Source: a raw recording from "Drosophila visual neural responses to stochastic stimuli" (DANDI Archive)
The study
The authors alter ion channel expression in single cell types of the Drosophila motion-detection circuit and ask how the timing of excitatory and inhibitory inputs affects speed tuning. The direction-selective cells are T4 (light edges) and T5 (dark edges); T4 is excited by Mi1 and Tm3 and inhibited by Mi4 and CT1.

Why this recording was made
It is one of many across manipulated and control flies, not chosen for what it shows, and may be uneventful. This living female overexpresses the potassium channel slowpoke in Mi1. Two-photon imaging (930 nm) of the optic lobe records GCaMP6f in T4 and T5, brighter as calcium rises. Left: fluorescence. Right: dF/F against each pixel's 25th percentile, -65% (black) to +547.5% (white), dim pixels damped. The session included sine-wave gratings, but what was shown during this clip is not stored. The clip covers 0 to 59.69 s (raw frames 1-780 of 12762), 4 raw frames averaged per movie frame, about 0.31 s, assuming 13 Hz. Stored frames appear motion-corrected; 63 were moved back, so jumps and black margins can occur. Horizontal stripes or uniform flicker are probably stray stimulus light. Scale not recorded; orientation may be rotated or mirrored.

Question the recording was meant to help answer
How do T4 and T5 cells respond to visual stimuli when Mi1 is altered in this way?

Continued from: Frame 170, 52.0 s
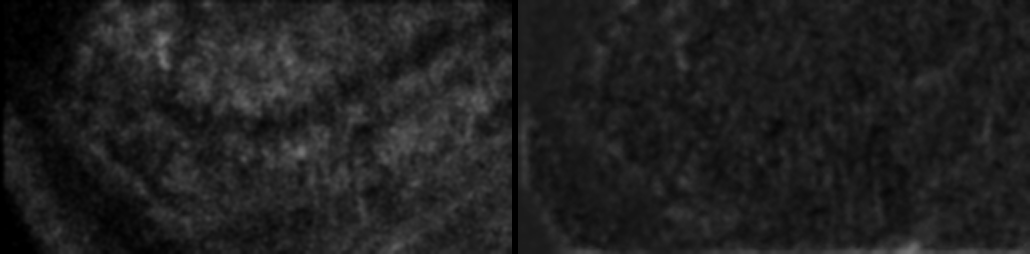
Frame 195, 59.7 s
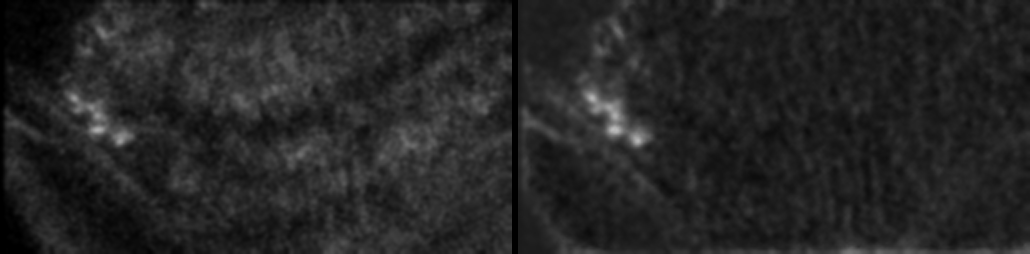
The T4/T5 population rests for about 4 s and is then driven again, in an order that resembles the activity at 8-11 s. dF/F is flat from 53.2 to 56.0 s with the band texture intact, so calcium was low and focus not lost. From 56.9 s fine neurites outside the lower band and a ring within it light up. At 57.2 s a lower-band group near the tissue edge brightens together with a weaker group far along the band. The far group is strongest at 57.8-58.5 s as the edge group fades, and a beaded neurite runs from it away from the upper band, probably linking parts of one arbor. By 59.7 s that group is quiet and a chain of spots, probably varicosities or terminals, is bright at about the earlier edge site, slightly nearer the edge, with weaker activity in the upper band.

The lower-band site, the far group and then the edge spots followed one another in the same way at 8.3, 9.5 and 11.1 s, about 48.6 s earlier. At least two other flies of the dataset, one a control, show a similar recurrence, so a repeating visual stimulus is likely. The edge chain may be the start of another wave, but none is seen yet. The clip cannot show what slowpoke in Mi1 does to T4.

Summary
T4 and T5 dendrites compare inputs from neighbouring points in visual space, and their axons carry direction signals to the lobula plate. Mi1 and Tm3 excite T4, Mi4 and CT1 inhibit it, and extra slowpoke probably alters Mi1's timing. GCaMP6f reports calcium in T4/T5 processes that lie in curved bands, a thin outer process and a separate strip. The lower band is probably a pair of lobula plate layers; the rest remain unsettled.

After an upper-band flare at 0.3 s and a local rise at 3.7 s, the population was mostly quiet until about 8 s. Four calcium waves then crossed the bands, each in about 2 s. Two ran from the tissue edge inward, at 11.1-13.2 and 23.1-25.2 s, and two ran back toward the edge, at 33.8-36.3 and 46.2-48.3 s. Brain movement distorted outlines during the first but not its order. Between waves, single sites stayed or became active at 13-20, 28-33, 37.5, 45 and 50 s. Rests at 39-42 and 53-56 s were genuine silence. Activity at 57-59.7 s repeated the order seen at 8-11 s.

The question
The movie answers this in part. Direction-selective signalling survives in this fly: oppositely directed waves used different parts of the lower band, outer for the first two and inner for the last two. This is what neighbouring terminal layers with opposite preferences would show. Waves in the same order of directions and at similar times appeared in five other flies, two with the same manipulation, two genetic controls and one with CT1 altered. A shared visual stimulus is therefore the likeliest cause, although its identity is not stored.

No gross effect of altered Mi1 is visible. Local rises lasted about 0.6 s at half height here and in the comparison flies, but frames of about 0.3 s, display saturation and one fly per movie would hide modest changes. T4 and T5 are not separated, so T5, which lacks direct Mi1 drive, could account for the waves. Speed tuning would need known stimulus speeds, repeated trials and more controls.

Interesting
1. Each direction was crossed twice, in its own sublayer. The two passes could be bright and dark edges, which would separate T4 from T5, or repeats of one stimulus. Confidence is high for the sublayers and low for the pairing. The stimulus log, or T4- and T5-specific GCaMP, would settle it.

2. The activity at 8-11 s recurred about 48.6 s later, while the fixed-site activity at 13-20 and 28-33 s did not appear in the other flies. The first is probably stimulus-locked; the second could be spontaneous firing, local input or uneven GCaMP expression. Confidence is moderate, since the clip holds only one recurrence. The rest of the session and recordings in darkness would test this.

3. Brain displacement accompanied several active periods, notably at 10.5-13.5, 35.4 and 46.2 s. The fly may move when the scene moves, with a possible change in visual gain, since behavioural state modulates insect motion vision in other work (PMC3411070); or depth shifts may merely alter brightness. Confidence is low. Volumetric imaging with a calcium-insensitive marker and behaviour tracking would separate these.

